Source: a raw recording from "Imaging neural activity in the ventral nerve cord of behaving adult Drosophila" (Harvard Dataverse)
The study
The authors open the dorsal thorax of adult flies, removing flight muscle and part of the gut, for two-photon imaging of the nerve cord and neck connective while the legs move freely.

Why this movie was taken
It is one whole trial of many, collected to assess the functional properties of Moonwalker Descending Neurons (MDNs). Earlier work showed that artificially activating them makes flies walk backwards; their natural activity was unknown. A tethered female expressing GCaMP6s and tdTomato with the MDN driver stands on an air-supported ball. Left: x-z cross-section of the neck connective, 0.123 µm/px horizontally; vertical is depth, scale unknown. Spots are cut axons, elongated by the optics, not individually identified; other axons may be included. Cyan: GCaMP6s (calcium); red: tdTomato (activity-independent); white: both. Cyan rising relative to red reports calcium; changes shared by both suggest tissue motion, which is uncorrected. Right: infrared side view, synchronised within about 1 frame; yellow is a computed movement tint; black means no video (available 0.8-245.4 s). 300 frames, 0.821 s apart, 0-245.4 s; each left image averages 2 scans, smoothed, at fixed contrast. Steps and walking direction are not resolved. The fly's left/right is unrecorded. Air puffs: 120.6, 124.2, 128.2, 132.2, 174.5, 179.0 s. No control group.

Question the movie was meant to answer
Does calcium in these axons change during the trial, and how, if at all, do any changes relate to the fly's movements and the air puffs?

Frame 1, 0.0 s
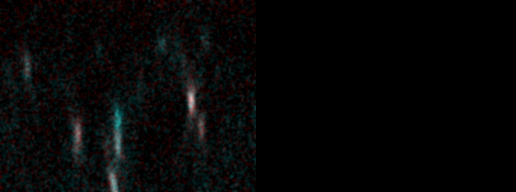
Moonwalker descending neurons carry commands from the fly's brain to the leg circuits of the ventral nerve cord, and their axons pass through the neck connective, where this optical section cuts across them. In other work there are four MDNs, two per side (PMC13001486), and activating them artificially makes flies walk backwards (PMC7710706). When such an axon fires, calcium enters through voltage-gated channels and GCaMP6s brightens, then fades slowly enough to blur individual spikes into bouts of activity. TdTomato in the same axons ignores calcium, so it reveals when tissue motion is shifting both signals. The trial asks whether natural firing accompanies the fly's own movements or the air puffs, the first of which comes two minutes from now.

At this moment several axons are in the plane, and they differ in balance. One near the middle is rich in GCaMP6s, especially at one end of its profile, perhaps because two axons overlap in depth. A profile to one side and a close pair on the other are nearly balanced, pale with a slight lean toward tdTomato, so their calcium could be low or moderate. A single frame cannot separate activity from unequal expression of the two proteins, so this is only a starting reference. The fly's behaviour is unknown, because no video exists yet.

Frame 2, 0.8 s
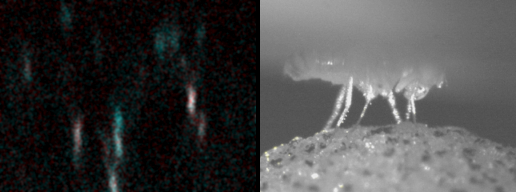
The fly is standing with its legs set down on the ball and shows almost no movement. Standing is not passive: leg motor neurons must keep muscles contracting to hold this posture, and here they do so without any clear change in the main descending axons over this one interval. The GCaMP6s-rich axon near the middle keeps a similar balance against tdTomato, and the nearly balanced profiles on either side keep theirs. That persistence fits steady resting calcium, or a fixed difference in expression, better than a brief burst of firing.

Toward one edge of the depth range, a diffuse patch and a smaller spot gain GCaMP6s signal. The patch's faint tdTomato signal brightens as well, so tissue drifting into the plane is a likelier cause there than a calcium rise in weakly labelled processes, though autofluorescence is also possible and one interval cannot decide.

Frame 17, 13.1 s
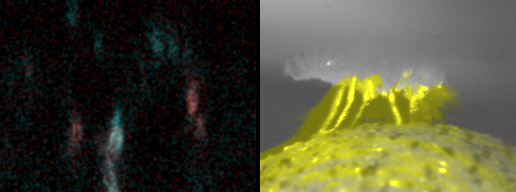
The fly has gone from standing to vigorous leg movement, probably walking: from 1.6 s its legs take up new positions from sample to sample and the ball moves beneath them, with only a brief lull at 6.6 s. Rhythmic leg circuits in the nerve cord are presumably driving this, but the direction is unresolved. The labelled axons show no calcium rise to match. Instead, the profiles on either side lose GCaMP6s relative to tdTomato over the first several seconds of movement and stay that way. The fall is largest in the upper profile of the close pair, whose ratio roughly halves by 9 s while its tdTomato holds steady, so calcium in that axon was probably higher during the opening stance than during this movement. Reduced firing is the likeliest explanation, though fading from activity before the trial is also possible.

The GCaMP6s-rich middle axon dims at 6.6 s, then looks broader and whiter at 13.1 s. TdTomato changes alongside it, so tissue motion is the likelier cause. The diffuse patch persists without growing steadily, which weakens the earlier suggestion of rising calcium there.

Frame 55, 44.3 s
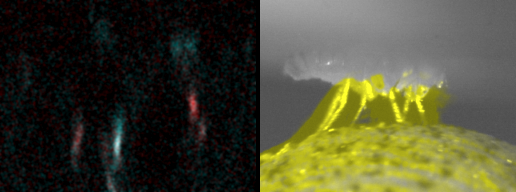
The fly keeps up vigorous leg movement, probably walking, with legs repositioned in every sample and the ball moving, yet the labelled axons show no sustained calcium rise. The side profiles stay tdTomato-dominated throughout, so whatever sustains this bout probably does not need strong firing in them. That would suit neurons reserved for backward walking, but the direction is unresolved, and bleaching or unequal expression could also keep their GCaMP6s low.

The middle axon dims at 23.8 s and is brighter again by 28.7 s. Its tdTomato falls too, the neighbouring profiles shift sideways together, and a small profile near one side briefly gains both signals. The connective is probably moving through the optical plane as the fly strains, so this is not good evidence of firing. By 33.7 s the middle signal resolves into two adjacent strands, supporting the earlier idea of two axons. The diffuse GCaMP6s-channel patch changes shape without growing steadily, and its origin remains open.

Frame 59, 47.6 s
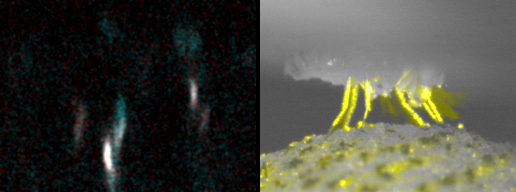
One side axon probably takes in calcium as the bout of leg movement eases. The upper profile of the close pair is tdTomato-dominated through 45.1 s, begins to gain GCaMP6s at 46.0-46.8 s and is nearly white by 47.6 s, its ratio more than doubled. Tissue motion alone should not change that balance, so a burst of firing is the likelier cause, although a different axon sliding into the plane could mimic it. Its low GCaMP6s earlier therefore probably reflected low calcium rather than bleaching or poor expression. Its close neighbour pales slightly at 47.6 s, perhaps a weak shared rise, while the opposite side profile barely changes, so the axons are not recruited equally.

The deeper of the two middle strands brightens sharply at 46.8 s and stays bright, but both its signals rise in proportion while the side profiles move to shallower depth. The connective has lifted this strand into the field, so its brightening is not evidence of firing.

The legs are still swinging at 46.8 s, but by 47.6 s they and the ball move less. No puff has been given, so any firing is spontaneous, perhaps tied to slowing or changing gait; direction remains unresolved.

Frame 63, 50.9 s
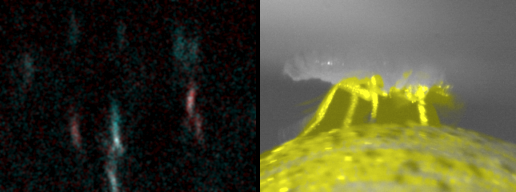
The side axon's calcium falls back while the legs work harder, so its brief burst probably ended near 47.6 s. The upper profile of the close pair goes from nearly white to pinkish at 48.4 s and is tdTomato-dominated again by 50.9 s. A decline over a few seconds suits calcium being cleared and GCaMP6s slowly releasing it, although another axon sliding out of the plane could look similar. The deeper middle strand dims too, but its tdTomato falls with it, so motion probably accounts for much of that.

At 49.2 s most profiles appear doubled, because the connective shifted between the two averaged scans; that sample says little about calcium. The legs then spread widely, and the ball surface blurs as it turns faster at 50.1 and 50.9 s. The easing noted earlier was therefore only a brief lull. With calcium falling as movement intensifies, this axon does not simply track leg vigour; a link to a gait change remains possible, with direction unresolved.

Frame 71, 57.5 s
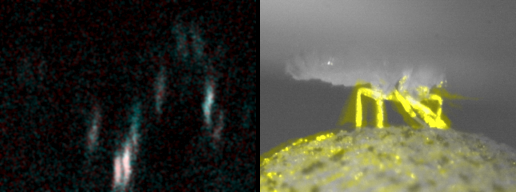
The side axon probably fires again as the bout of walking-like movement breaks off, which strengthens the earlier link with slowing or changing gait. While the ball turns fast, through 55.0 s, the upper profile of the close pair stays tdTomato-dominated. By 56.6 s it is nearly white, and by 57.5 s GCaMP6s predominates. The connective shifts sideways between those last two samples, but the spacing among the established profiles is preserved, so a different axon sliding into its place is less likely. The other side profiles also lose some of their tdTomato excess, perhaps a weaker calcium rise.

The deeper middle strand brightens strongly and a small profile appears beside it, but both gain tdTomato too, so tissue motion probably contributes much of this.

Meanwhile the legs regroup and the ball nearly stops by 57.5 s, though the legs still move, perhaps adjusting posture or grooming. Calcium could accompany stopping or the new leg action; the sampling cannot show which comes first, and no puff has been given.

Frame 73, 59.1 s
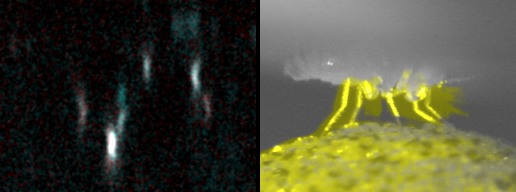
The side axon's calcium stays raised as the fly starts moving again, so its activity is not confined to the brief slowing. The upper profile of the close pair remains white to GCaMP6s-rich through 59.1 s, although GCaMP6s predominates a little less than at 57.5 s. In the earlier burst it had begun returning toward tdTomato within one sample, so firing probably lasted longer or was stronger this time, with slow indicator decay contributing. The profile on the other side was briefly paler at 57.5 s and falls part of the way back, while the close neighbour drifts down from a smaller rise. A weak shared rise therefore remains possible, but one axon dominates.

The deeper middle strand reaches full brightness, but its two signals keep almost the same proportion to each other as they grow. Motion that brings the strand into the field explains this without added calcium. The small profile beside it vanishes at 58.3 s and returns; it probably left the plane and came back.

The legs spread and swing at 58.3 s, and by 59.1 s the ball is turning strongly. Calcium therefore spans the slowing and restart, which fits a change of gait, but direction remains unresolved.

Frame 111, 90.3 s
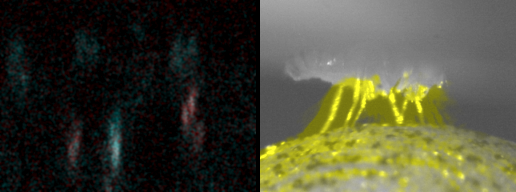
The side axon's calcium bout ends, the fly freezes without firing resuming, and then a strong bout begins in the middle of hard movement. The upper profile of the close pair returns to tdTomato dominance by 63-64 s. From about 67 to 69 s the fly stands completely still, with legs planted and the ball at rest, yet this axon's ratio stays flat. It pales only briefly at 70.6 s, just after the legs start again. Stopping is therefore not enough to make it fire.

The profile is tdTomato-dominated again at 74.7 s, with the legs stepping and the ball turning fast. It then gains GCaMP6s quickly, peaks at 78.0 s with more than three times its 74.7 s ratio, and is back near tdTomato dominance by about 83 s. The close neighbour and the opposite side profile pale together at 77-79 s, while tdTomato stays steady. This is probably a shared rise, weaker in those two axons, and movement does not pause before it. It weakens the earlier link with slowing or stopping; a gait change remains possible, with direction unresolved.

By 74.7 s the connective has shifted in depth: the side profiles lie deeper together, the deeper middle strand largely leaves the field, and GCaMP6s-rich patches appear on the shallow side. These probably drifted in rather than became active.

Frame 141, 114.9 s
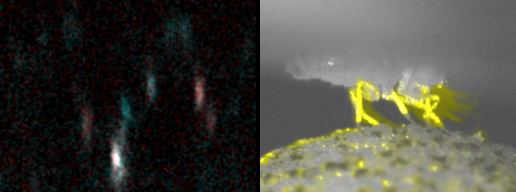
The side axon fires again, in two bouts close together, while leg movement becomes less regular. The upper profile of the close pair is tdTomato-dominated through 98.5 s, GCaMP6s-rich at 102.6 s, pinker at 105-106 s, GCaMP6s-rich again from 106.7 to about 110 s, and tdTomato-dominated by 114.9 s. Its close neighbour and the opposite side profile also pale near 102.6 and 109 s, so weaker shared rises are probable.

Just before this the connective jolts sharply, at 101.0 s, and then lies at a shallower depth: side profiles and shallow patches move together, supporting drift as the patches' origin. The deeper middle strand re-enters with bright tdTomato, so its brightening is mostly motion. The small profile beside the middle strands also reappears.

The ball is still turning at 102.6 s, pauses briefly at 110.0 s while calcium is already declining, and is nearly still by 114.9 s, with legs drawn together and moving, perhaps grooming. Calcium has fallen by then, so neither stopping nor this leg action reliably raises it. Slowing or a gait change remains possible, direction unresolved, and no puff has been given.

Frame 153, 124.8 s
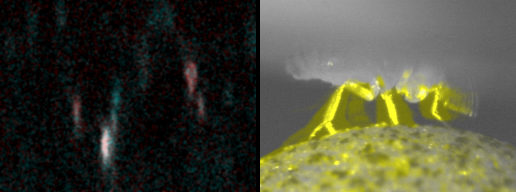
The side axon probably starts taking in calcium while the fly is standing, in the last sample before the first puff. The legs and ball are almost motionless from 116.5 to 119.8 s. The upper profile of the close pair stays mostly tdTomato-dominated through 119.0 s, then whitens at 119.8 s and is GCaMP6s-rich in the next sample, which contains the puff at 120.6 s. Spontaneous firing or preparation to move could explain a rise at that moment, but not walking or slowing. Only one sample separates the two events, so the puff could still have added to the peak.

By 121.5 s the legs and ball move vigorously, probably startled into walking. The axon is still white and the other side profiles look less tdTomato-dominated, perhaps a weak shared rise. TdTomato dominance returns by 123.9 s despite ongoing movement. A second puff follows at 124.2 s, although a response to that puff may not have developed yet.

The small profile near the middle fades during standing and reappears with movement, consistent with tissue shift.

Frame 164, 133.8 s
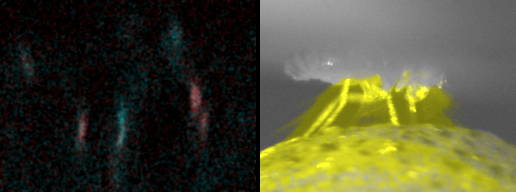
The side axon does not visibly respond to the second or third puff, although the fly keeps moving hard. The upper profile of the close pair stays tdTomato-dominated from 124.8 to 132.1 s, long enough after the puffs at 124.2 and 128.2 s to show a burst as slow to fade as earlier ones. It remains so at 133.8 s, 1.6 s after the fourth puff, though a late response to that puff is still possible. The puff is therefore not a reliable trigger for this axon, which makes the rise around 119.8 s more likely to be spontaneous.

The legs probably do respond: leg movement grows after the third and fourth puffs, and the ball blurs as it turns faster at 132.1 and 133.8 s. If the fly detects the puffs, it speeds up without visible help from these axons, so vigorous movement alone is not enough to activate them either.

The deeper middle strand keeps a near-constant balance while its brightness fluctuates. By 133.8 s it has largely vanished as the side profiles shift deeper and a faint profile appears on the shallow side, so the connective has probably moved during the fast bout, as it did near 74.7 s.

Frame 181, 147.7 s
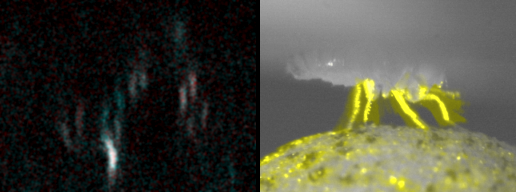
The side axon did not respond late to the fourth puff. The upper profile of the close pair is still tdTomato-dominated at 136.2 and 138.7 s, well after the puff at 132.2 s. Of the four puffs so far, only the first coincided with raised calcium, and that rise had probably already begun.

A weaker rise may follow while the fly is still moving hard. The same profile is paler at 141.2 and 142.8 s, as the ball blurs with fast turning, pinker at 145.3 s and paler again at 147.7 s. It never becomes GCaMP6s-rich as in earlier bursts. The opposite side profile also pales at 142.8 and 147.7 s, so a small shared rise is possible. However, the connective shifted between averaged scans at 138.7, 145.3 and 147.7 s, doubling profiles and making their balance less certain.

By 147.7 s the legs regroup and the ball slows. The deeper middle strand is brilliant in both signals and the small profile near it is back, mostly because the connective has returned toward its earlier depth.

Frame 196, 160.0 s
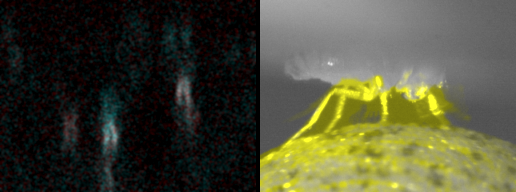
The side axon probably fires again without a puff, in two bouts close together. The connective moves so much between averaged scans at 149.4 s that profiles are doubled. By 151.8 s the upper profile of the close pair is white, and at 153.5-154.3 s GCaMP6s-rich. Its neighbour and the opposite side profile pale only slightly, so one axon is again the main participant. It is pinkish by 155.9-156.8 s, a fall over two to three seconds that suits indicator decay after firing stops. It whitens again at 157.6 s and is GCaMP6s-rich at 159.2 s, in a sample without doubling, so a second rise is probable. At 160.0 s it is mixed again.

The deeper middle strand fluctuates widely in both signals, so it gives no clear sign of sharing this firing.

The fly keeps moving its legs vigorously throughout. The ball blurs less at 151.8 and 154.3 s and more at 149.4, 155.9 and 160.0 s, so the first bout coincides with slower ball motion. That suits a gait change, but the 78.0 s bout came during strong motion, and direction remains unresolved.

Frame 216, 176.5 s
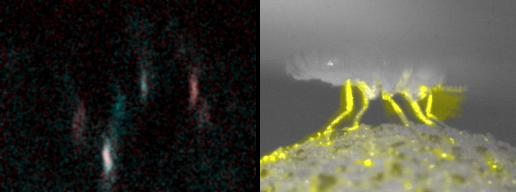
The side axon stays quiet through hard walking-like movement, a brief pause and, so far, the fifth puff. The upper profile of the close pair, mixed at 160.0 s, pales away through 162.5 s and is tdTomato-dominated from about 164 s in every later sample, so the second rise was brief. The legs keep repositioning and the ball turns strongly through 170.7 s. The ball may turn slightly less at 174.0 s, but it is still moving after the puff at 174.5 s and comes nearly to rest only by 176.5 s, with most legs planted. This pause could be a reaction to the puff or chance. Slowing therefore does not require this axon's firing, further weakening that link. At 2 s after the puff there is no calcium rise and no burst of walking, unlike after the first puff; a later response remains possible.

As movement subsides, the deeper middle strand separates and brightens in both signals, the small profile reappears, and the shallow patches fade. The connective has probably shifted back as the body relaxed, so these changes are weak evidence of firing.

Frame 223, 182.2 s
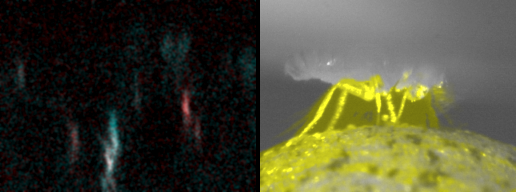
The side axon stays quiet as the fly resumes vigorous stepping, so neither of the last two puffs visibly activates it. The upper profile of the close pair remains tdTomato-dominated throughout, 7.7 s after the fifth puff and 3.2 s after the sixth, at 179.0 s. Starting to walk does not require its firing either.

Legs swing at 177.3 s and the ball is turning by 178.9 s, so this bout begins before the sixth puff, either spontaneously or as a delayed response to the fifth. The ball blurs more at 180.6 and 181.4 s; the puff may have speeded walking already under way.

The middle strands shift toward GCaMP6s at 180.6 and 181.4 s, possibly a modest calcium rise, but the deeper one is paler and pinkish again by 182.2 s. Meanwhile the side profiles move deeper, shallow patches return and the small profile near the middle fades. The connective has shifted as in earlier hard bouts, leaving that rise uncertain.

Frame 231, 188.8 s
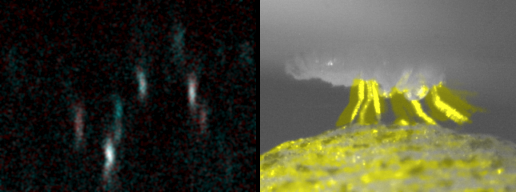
The side axon probably starts to fire again as hard walking-like movement gives way to a different leg action, nearly 9 s after the last puff, so it is probably spontaneous. The upper profile of the close pair stays tdTomato-dominated through 186.3 s, while the legs step widely and the ball turns fast, then pales at 187.9 s and is nearly white at 188.8 s. Its close neighbour and the opposite side profile remain mostly tdTomato-dominated, so one axon again dominates. Over the same samples the legs leave their wide stance and gather, and the ball moves less by 188.8 s. This resembles the 57.5 s bout, although the pause at 176.5 s came without one; a particular gait change fits better than slowing alone, with direction unresolved.

The side profiles move shallower as the small middle profile and deeper strand brighten, so the connective is shifting back. The small profile, greyish at 184.7 s, is now GCaMP6s-rich, perhaps from added calcium too.

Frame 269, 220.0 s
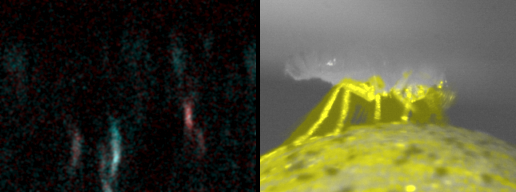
The side axon's firing builds into its longest bout so far, and its neighbours then probably join. The upper profile of the close pair is GCaMP6s-rich from about 193 to 198 s, while the legs move irregularly and the ball turns at varying speed. At 199.4 s the fly suddenly stands almost still, with little more than one leg moving. In that same sample this axon, its close neighbour and the opposite side profile all shift strongly toward GCaMP6s, the clearest shared rise yet. The coincidence is too close for the sampling to show whether stopping or calcium came first. Their spacing is kept and tdTomato is steady, so drift is an unlikely cause, and 20 s after the last puff this is probably spontaneous. Inputs common to both sides could recruit them together; in other work the MDNs are also coupled by gap junctions and fire synchronously (PMC13001486).

The fly is almost still for under two seconds, yet calcium keeps rising to a peak at 201.1 s, in the sample when the legs and ball move again. It then falls while stepping continues on a turning ball, and has mostly gone by 206.0 s, a decline that slow calcium clearance and indicator decay could largely explain. A smaller rise follows at 208.5-209.3 s in the upper axon and the opposite one, during hard movement, and by 220.0 s all are tdTomato-dominated. Stillness or preparation to move could contribute to the large rise; direction remains unresolved.

The deeper middle strand largely leaves the plane as the connective shifts deeper.

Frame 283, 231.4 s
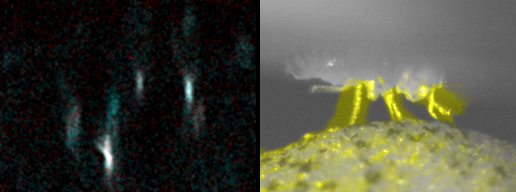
The side axon probably fires again as hard walking-like movement gives way to another leg action, more than 50 s after the last puff, so a puff is an unlikely cause. The upper profile of the close pair stays tdTomato-dominated through 227.3 s while the legs step widely and the ball turns, fastest around 225.7 s. It is nearly white at 229.8 s, with the ball still turning, and GCaMP6s-rich by 231.4 s, when the ball moves less, the legs have gathered and one is held out almost horizontally. Calcium therefore starts rising before this posture is seen. The sequence resembles 57.5 and 188.8 s, strengthening a link with some movement transitions, though not all; direction remains unresolved.

The opposite side profile also shifts toward GCaMP6s, and the close neighbour turns greyer, so a weaker shared rise is probable, as at 199.4 s. The deeper middle strand and small profile brighten in both signals as the connective shifts back, mostly through motion.

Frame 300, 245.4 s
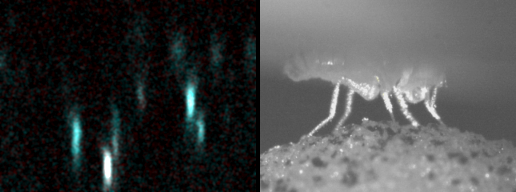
The labelled axons on both sides probably fire together twice, first around a brief pause in movement and then through the longest quiet stance of the trial. The legs and ball slow sharply at 233.1 s, and by 233.9 s, with the fly moving again, all three side profiles are GCaMP6s-rich, peaking at 234.7 s. They turn greyer by 238.0 s as the legs keep moving. At 239.7 s the fly plants its legs and stops, and in that same sample all three gain GCaMP6s again. They climb for about two seconds and stay high through 245.4 s. Several seconds of maintained calcium without the fall seen after earlier bouts probably needs continued or repeated firing. The established spacing is kept, while the small middle profile stays greyish and the deeper strand white, so drift or a general loss of tdTomato is less likely.

The neighbours' low GCaMP6s earlier therefore reflected at least partly low calcium, not just poor expression. As at 199.4 s, a strong shared rise coincides with stopping. Stillness is not sufficient, because the stop around 67-69 s raised nothing and the stance before the first puff raised mainly one axon at its end. It is not necessary either, because a weaker shared rise came during hard stepping at 78.0 s. The last puff came over a minute earlier, so this is probably spontaneous. Any tie to backward walking remains untested here.

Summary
Moonwalker descending neurons carry brain commands through the neck connective to leg circuits in the nerve cord. Firing admits calcium, raising GCaMP6s relative to calcium-insensitive tdTomato. The fly mostly alternated hard, walking-like leg movement with weaker leg actions and short stops. The side axons were nearly balanced while it stood at the start, lost GCaMP6s as it began to move, and stayed low through most hard movement. The upper axon of the close pair showed probable calcium bouts around 47, 57-61, 78, 102-110, 120, 152-159, 188-205 and 230 s onward. Its neighbour and the opposite side axon joined weakly in several of these, most clearly at 77-79 s, then strongly at 199-204 s (peak 201.1 s), at 233-237 s (peak 234.7 s) and from 239.7 s to the end, as the fly stood still. The middle strands' brightness changed mostly because the connective moved.

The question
Calcium does change: all three side profiles go from tdTomato-dominated (50.9, 176.5 s) to GCaMP6s-rich (245.4 s), with tdTomato steady and spacing kept, which motion alone would not explain. Over the whole trial calcium was lower when the legs moved more. The upper axon's typical ratio was about 0.6 in hard movement, 1.1 in weaker movement and 1.5 when still (display units). Much of this rests on the last minute, and before 189 s the relation is weak and seen mainly in the upper axon. It has exceptions: the stop at 67-69 s raised nothing, the pause at 176.5 s came without firing, and the shared rise at 78.0 s came during hard stepping. In another trial of the same fly, the same three axons were strongly active through two long stances but not in every stop, whereas a trial of a second fly showed no clear relation. Puffs were not reliable triggers: the rise at 119.8 s probably began before the first, and later puffs raised leg movement in some cases but not calcium. Backward walking cannot be tested, because direction is unresolved; without a control, causes cannot be established.

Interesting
First, the three axons rose together within one 0.8 s sample at 199.4 and 239.7 s, although earlier bouts were mainly in one axon. Shared brain input could do this, as could electrical coupling: MDNs are reported to be joined by gap junctions that make them fire synchronously (PMC13001486). I am confident of the shared rise, less of the mechanism. Motion-corrected ratios from identified axons, with and without the gap junction protein, would test it.

Second, the strongest firing came as the fly stopped and stayed still (199.4, 239.7-245.4 s). It might halt or oppose forward stepping, prepare a reversal, or reflect a brain state; sampling cannot show whether stopping or calcium came first. I am fairly confident of the coincidence in this fly only. Faster imaging with ball and leg-joint tracking over many trials, and silencing MDNs during stance, would test it.

Third, the side profiles tended to lie deeper in hard bouts and shallower during weaker leg actions (74.7, 133.8, 188.8 s). Body or neck muscle strain may pull the connective. I am moderately confident, because the overall correlation is weak. Volumetric tdTomato imaging with neck-muscle recording would test it, and show how much apparent activity is mechanical.

